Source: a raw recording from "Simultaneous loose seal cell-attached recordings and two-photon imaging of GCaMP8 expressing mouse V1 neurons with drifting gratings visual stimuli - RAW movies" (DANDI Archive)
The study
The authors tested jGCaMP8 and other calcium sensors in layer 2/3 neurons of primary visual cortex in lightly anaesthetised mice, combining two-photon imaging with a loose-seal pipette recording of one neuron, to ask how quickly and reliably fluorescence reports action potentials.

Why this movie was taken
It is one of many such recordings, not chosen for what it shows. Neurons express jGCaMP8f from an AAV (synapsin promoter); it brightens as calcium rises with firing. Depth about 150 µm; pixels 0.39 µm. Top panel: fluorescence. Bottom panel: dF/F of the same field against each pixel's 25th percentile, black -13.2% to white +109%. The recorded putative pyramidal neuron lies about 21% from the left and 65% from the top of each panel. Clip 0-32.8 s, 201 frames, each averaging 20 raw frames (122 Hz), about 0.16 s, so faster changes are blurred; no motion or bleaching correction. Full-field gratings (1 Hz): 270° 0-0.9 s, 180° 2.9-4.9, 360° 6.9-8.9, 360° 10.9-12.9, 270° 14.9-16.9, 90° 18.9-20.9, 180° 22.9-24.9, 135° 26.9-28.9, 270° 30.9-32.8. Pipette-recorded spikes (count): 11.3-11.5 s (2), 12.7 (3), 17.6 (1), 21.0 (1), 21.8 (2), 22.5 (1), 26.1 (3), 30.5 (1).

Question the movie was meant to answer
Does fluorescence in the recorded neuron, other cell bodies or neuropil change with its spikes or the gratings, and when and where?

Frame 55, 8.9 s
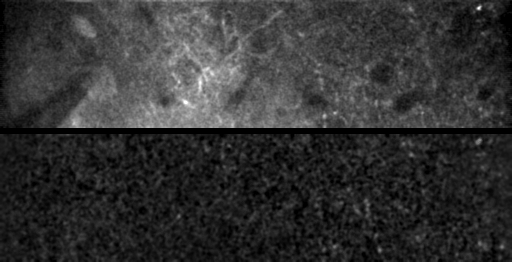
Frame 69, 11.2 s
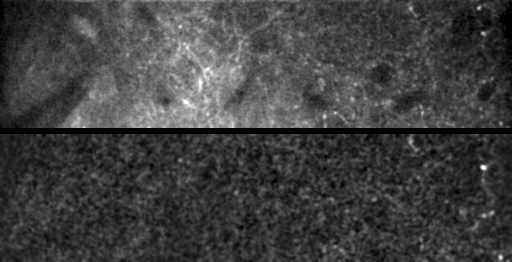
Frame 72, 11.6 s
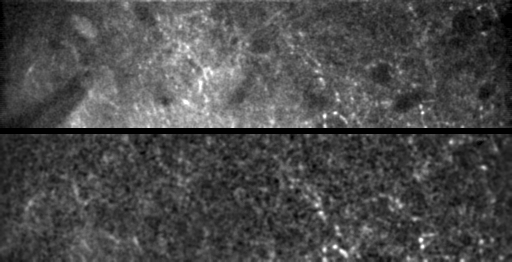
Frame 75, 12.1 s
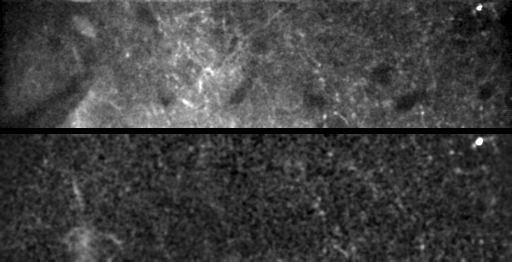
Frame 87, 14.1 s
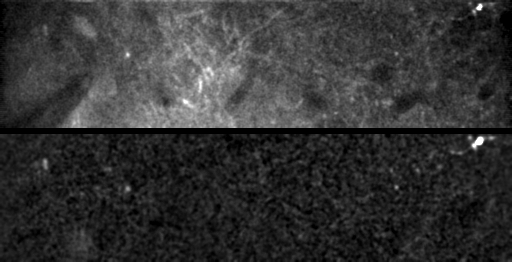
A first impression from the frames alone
A second group of neurites (set B) recurs together and mostly alternates with the far-edge axon group (set A). Seen: the spot and the short process are bright together at 8.4, 11.2, 23.3, 25.3 and 26.9 s, with the lower beads joining in most of these. The notes report these as separate local events. The far-edge structure (set A) is dark or only weakly raised at 11.2, 23.3, 25.3 and 26.9 s and fading at 8.4 s. It is strong at 0-2.8, 5.4-7.7, 12.1-16.7 and 17.9-19.0 s, when set B is mostly dark. Both are faintly present at 13.1 s. The times fall in gratings and blanks, so set B is not simply visually driven. Inference: set B is one axon, or several co-active axons, that is a different source from set A. Their alternation could reflect competing inputs, two network states, or chance between two independent sparse axons.

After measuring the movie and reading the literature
A second co-active fibre set; alternation not established
At one edge of this mouse visual cortex movie, scattered bright dots light up together in seven of eight events, as branches of one or a few nerve fibres would, but their apparent turn-taking with a brighter fibre rests on one short clip, is broken at least twice, and does not clearly exceed chance.

Two tests the alternation claim needs could not be run: another movie of this field, and the raw 122 Hz data. Of those run, the set-level test is borderline (r -0.35, P 0.051) and fails after slow trend and background neuropil are removed from the spot pair (P 0.15). Alternation is therefore not established.

What is seen is a recurring group of neurites, set B. In 7 of 8 events of its brightest spot, at least four of eight other places brighten with it; this happens in 0 of 80 quiet frames. The hits total 45 of 64, against 12.4 expected and 31 at most in shifted data. Maps from separate halves of the clip recover the same places (208 pixels, shifted seeds at most 17). The grouping is not uniform. All eight join in only three events, three follow 7 of 8, five follow 4-6 of 8, and at 21.5 s the spot brightens alone. So a core group is firm, but one axon for all nine places is about an even bet. Bouton identity is inferred from shape; no process was traced.

Movement is not the cause before 27.5 s: shifts at B peaks are 0.3 pixel or less with steady focus. Later frames change focus and are excluded. Averaging 20 raw frames hides order within 0.16 s, so simultaneity is shown only at that scale.

Set A is a different source: long bouts, with correlated beads across about 175 µm (r 0.70-0.94 in both halves). Against B, all 90 member pairs are negative and 26 have P<0.05, but they repeat two signals. The spot pair gives P 0.026. Against alternation, overlap is 11 frames with 21 expected (P 0.11), onsets are unrelated, decay-corrected A gives P 0.12-0.47, and 3 of 8 B peaks fall while A is on (P 0.19). At 13.1 s both stand near 0.6. The test does detect a synthetic exclusive B. A had about four bouts, and the pair was chosen after viewing, so chance or a slow state suffices.

Visual drive and the recorded neuron's network remain open: three of eight B rises follow grating onsets closely (P 0.09) and three follow its spikes (P 0.057). Cause is untested.

The source paper analyses cell bodies and subtracts neuropil. Grouping scattered segments by shared activity into one axon is established (PMC12121936; PMC12488484), so only the A-B opposition would be new, and it needs a longer full-rate recording.

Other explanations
1. Direct alternation by competing inputs (about 15%, including a weak bias). For: 90 of 90 member pairs negative, set means r -0.35, P 0.051; spot P 0.026. Against: three joint events, onset r about 0, P 0.15 after trend and neuropil; pair chosen after viewing; A has about four bouts. 
2. Slow population state or trend affecting both (about 20%, part of the 85%). For: B follows background neuropil r 0.37, A -0.16; removing trend and neuropil halves r. Against: neuropil alone leaves r -0.39, P 0.038. 
3. B is several co-driven axons (about 50% for all nine places). For: 21.5 s spot only; (476,90), (461,77) rise at 19.4 s without the process or (501,124). Against: high noise-corrected r, zero lag; crowding or bouton-specific signals could give the extra events. 
4. Visual drive. For: 3 of 8 half-rises within 0.25 s of a grating onset, 0.97 expected, P 0.09; mean B 0.20 in gratings, 0.13 in blanks. Against: nothing at 2.9 and 14.9 s, little at 6.9 and 18.9 s, events in blanks; phase locking P 0.32. Not excluded. 
5. Coupling to the recorded neuron or its network. For: 3 of 8 half-rises within 0.6 s after a spike (12.85, 21.25, 23.02 s), 1.2 expected, P 0.057; trace r 0.19, P 0.051. Against: none at the 26.1 s triplet; several events without a preceding spike. B is unlikely to be its own process; shared population activity not excluded. 
6. Motion, focus or display (about 2% before 27.5 s). Steady frames at B peaks. After that image correlation falls to about 0.57 and nothing is claimed. The A spot is clipped in up to 43% of pixels, which flattens its peaks only.

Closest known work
Nearest: PMC12121936 (opened): pipeline grouping scattered two-photon axon ROIs by activity correlation into one neuron because axons weave through the plane. Same: the logic and appearance of sets A and B. Differs: CA3 axons in CA1, awake, cross-environment validation at r>0.7; no alternation. Left as new: only the particular A-B negative correlation, which is not established. 
PMC12488484 (opened): boutons on the same corticostriatal axon share most transients but some are bouton-specific; axon pairs with r>0.7 taken as likely one neuron. Same: threshold logic, and a possible parallel to the spot-only event at 21.5 s. Differs: striatum, awake, traced axons. 
PMC8918919 (opened): LPN/LGN axons in V1 under light isoflurane-chlorprothixene. Same area and anaesthesia; differs in labelled source, 2 Hz imaging, tuning question. 
PMC5792425 (opened): bouton structure and somatic correlations in mouse V1; not axon co-activity. 
PMC4366501 (not opened; abstract only): neighbouring cerebellar parallel fibres show clustered activity. 
No paper on alternating axon pairs in V1 surfaced in the abstract-level searches.

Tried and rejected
Tried: strict alternation (contradicted by joint events); onset-onset and decay-corrected tests (no effect); grating locking, 2 s rhythm and spike coupling (none passes 0.05); drift or focus as the cause of B before 27.5 s (rejected); distant left places (236,59), (188,45), (203,75): r 0.46-0.64, not claimed; ranking spots against A: B members are among the most negative of 105, but share one signal, and 6.7% of all spots reach P<0.03. The spot detector missed A because it is on for most of the clip; A was measured in hand-placed ROIs. Corrected on review: 21.5 s is a spot-only event, not joint, and the 12.7 and 22.5 s spikes also precede B rises. 
Processing: each frame averages 20 raw frames, so onsets closer than 0.16 s, and independent events within that time, are merged; this could make successive firing look simultaneous but could not repeat the same pattern in 7 of 8 events. Smoothing (0.8 px) and registration cannot link places tens of pixels apart. The background ring can lower a trace when a neighbour brightens, but A-B negativity also holds for B and A members far apart. Excerpting matters most for alternation: 33 s of a 160 s file, A already on at frame 1.

